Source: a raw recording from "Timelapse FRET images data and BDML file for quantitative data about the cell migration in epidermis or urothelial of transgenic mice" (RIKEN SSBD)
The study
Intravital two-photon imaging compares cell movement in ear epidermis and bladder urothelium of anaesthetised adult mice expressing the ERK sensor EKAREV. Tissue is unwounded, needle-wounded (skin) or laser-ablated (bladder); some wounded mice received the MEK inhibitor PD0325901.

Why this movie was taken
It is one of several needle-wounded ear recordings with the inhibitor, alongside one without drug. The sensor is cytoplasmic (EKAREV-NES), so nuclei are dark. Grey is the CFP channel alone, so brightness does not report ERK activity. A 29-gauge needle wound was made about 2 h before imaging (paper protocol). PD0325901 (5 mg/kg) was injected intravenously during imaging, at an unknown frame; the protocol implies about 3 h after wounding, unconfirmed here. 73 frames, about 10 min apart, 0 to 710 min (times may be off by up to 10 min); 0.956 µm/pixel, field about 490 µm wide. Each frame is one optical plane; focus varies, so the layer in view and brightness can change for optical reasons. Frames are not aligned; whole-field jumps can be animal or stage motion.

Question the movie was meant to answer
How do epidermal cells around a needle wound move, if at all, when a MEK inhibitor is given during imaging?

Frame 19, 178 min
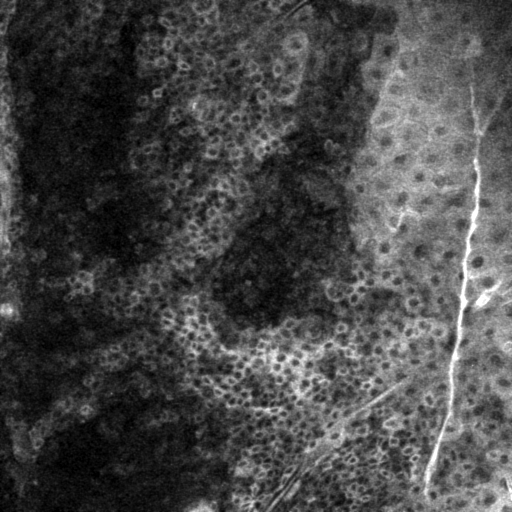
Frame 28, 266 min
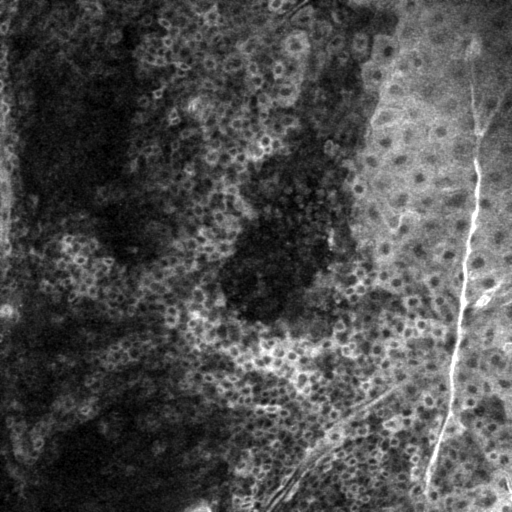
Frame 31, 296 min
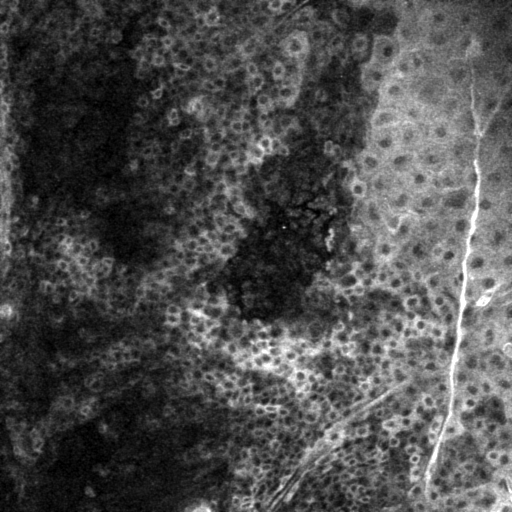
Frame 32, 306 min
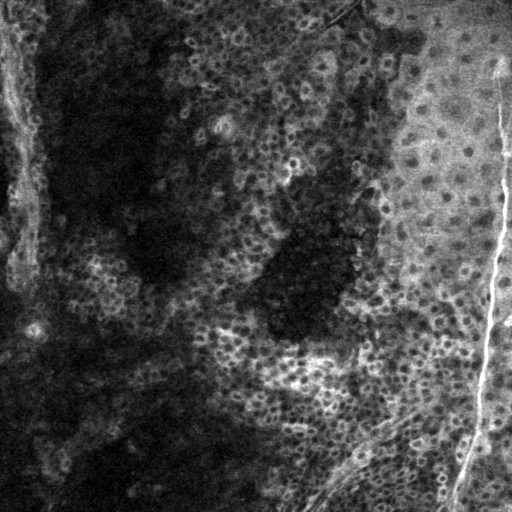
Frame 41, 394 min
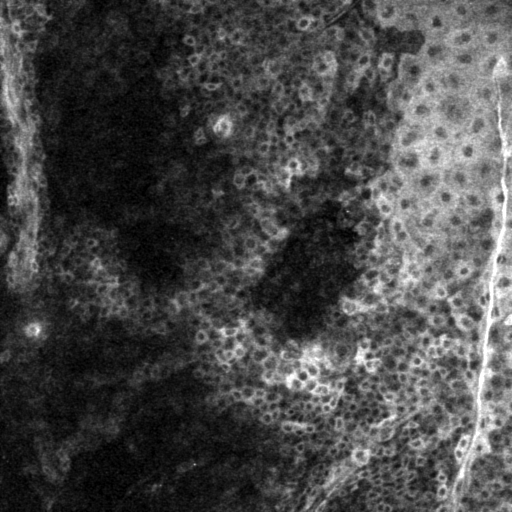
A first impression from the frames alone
Cell rows keep flowing toward edges that hardly advance. Seen: my notes record several rows on the left and below continuing inward while the pointed left group stays within about 2 µm per interval after about 237 min, and the lower edge gains little. Rows entering a nearly fixed edge must compress, pile up, leave the plane or slip beneath it. Established: basal cells are reported to jam at scratch-wound edges before entering the bed [PMC7723264]. Inference: any drug effect may act on entry into the bed rather than on sheet flow. Against this, one optical plane could miss thin cells that have already gone beyond the visible edge.

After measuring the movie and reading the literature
Cells behind a lagging wound edge don't crowd
In one mouse ear wound given a drug that blocks ERK signalling, skin cells on the left and lower sides kept moving in somewhat faster than the visible wound edge, yet the cells seen behind that edge became sparser rather than more crowded, though a single image plane cannot show whether some cells slipped above or below it.

The first reader saw rows of small cells flowing toward a wound edge that hardly advanced, and reasoned that they must compress, pile up, leave the plane or slip beneath. First, what cannot be tested: one plane per time point and an unknown injection frame leave depth and drug effect open. Everything below comes from one wound; the 27 rays are neighbours, not replicates.

The flow is real. After correcting two field jumps and slow drift, rows 10 um behind the edge move inward at about 4 um/h until frame 56 and 1.8 um/h later. From frame 32 speed falls away from the edge on 25, 27 and 20 of 27 rays in successive intervals; in frames 19-31 on only 14. At 25-60 um the tissue is stretched along its path in 8 of 8 sector-bands, frames 32-56.

The lag is also real from frame 32. The bright edge is slower than the row 18 um behind it on 23, 21 and 21 of 27 rays, by 0.8, 1.6 and 2.7 um/h. "Hardly advances" fits only the end, after frame 57. At lower left a dimmer strip runs ahead of the bright edge, but even this dim front lags on 19, 13 and 22 rays, so it explains only part.

Crowding is not seen. Density in the first 60 um falls from about 8.4 to 5.8 nuclei per 1000 um2 in single frames, against 8.3 to 7.7 in a far control. In bands that move with the tissue it falls or holds in 11 of 12 cases. Real images squeezed by 30% read 17-28% denser, so strong crowding would have shown; 10% might not.

Against this reading: lower rows shortened slightly (0.91-0.96) in frames 19-31; the first 12-25 um contracts to 0.56-0.93 in area in frames 32-56, with radial shortening at upper left; left-side density rises briefly on small counts. Because nuclei are lost from moving bands, some front cells may leave the plane, which the first reader also listed. Smoothing and three-frame averaging do not produce the density fall, since single frames show it; choice of plane from the z-stack and focus could produce part of it and of the lag.

The no-drug movie shows the speed gradient too and a lag in 2 of 4 intervals, so a drug effect is not supported. Its leading band spreads (8 of 8 ratios above 1), unlike here (0.87, 1.02): a lead only.

The nearest paper opened, PMC7723264, already reports sheet movement, jamming before entry and faster cells near the wound. The source paper was not found.

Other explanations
1. In-plane compression or jamming of rows at the edge: about 8%. For: lag on 21-23 of 27 rays after frame 32; mild radial shortening nearest the edge. Against: density falls or is unchanged in 11 of 12 co-moving band-intervals; a 30% squeeze would have been seen.
2. First-row cells leave the plane or slip beneath (one of the first reader's own options): about 45%, compatible with the best account. For: the lower 10-30 um band shrinks 13% in area and goes 12->8 nuclei, frames 33-55; larger, suprabasal-like nuclei appear. Against: small counts; poor detection near the edge gives the same result; not testable in one plane.
3. Focus, brightness or threshold moves the apparent edge: about 40% for part of the lag. For: mean brightness drops at frames 32 and 57; the lower-left advance changes from 8 to 15 um with threshold. Against: the dim front also lags on 19 and 22 of 27 rays in two intervals.
4. The inhibitor blocks entry into the bed but spares sheet flow: about 6%. Against: injection frame unknown, one control movie, and the no-drug movie also shows lag in 2 of 4 intervals.

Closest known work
Nearest, opened: PMC7723264, intravital mouse back-skin scratch wounds. Same: basal cells move as a connected sheet, jam at the wound before entering, and cells nearer the wound move faster (0.05 vs 0.025 um/min, about 3 vs 1.5 um/h, on a 0.5-1 mm scale). Differs: back skin, no drug, layers resolved; the passages read give no row density. Left as new: only the measurement that an edge lag here is not accompanied by in-plane crowding, in one wound.
PMC4337632 (opened): ERK waves from ear wounds; passages read give no row-versus-edge speeds.
PMC8548211 (opened): ERK waves in MDCK collective migration; background only.
PMC4660216 (abstract only): about 70 rows behind a mouse wound loosen.
PMC3840932 and PMC5581297 were tried and are not in the open collection.

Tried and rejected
- First nuclear detector missed many visible nuclei; replaced by a locally normalised one with a far control, then tested on squeezed images and on single frames. It under-reads compression.
- My earlier view that a dim front mostly explains the lag: narrowed, because the dim front also lags on most rays in three of four intervals.
- Edge estimates before frame 19 at left are unstable because bed and rim are similarly bright; not used.
- Strain within 25 um of the edge may include bed texture.
- First registration script failed on an argument; rerun in a check.
- 20150917: counts too small. 20150921: 31 px cumulative drift and poorly defined edge.

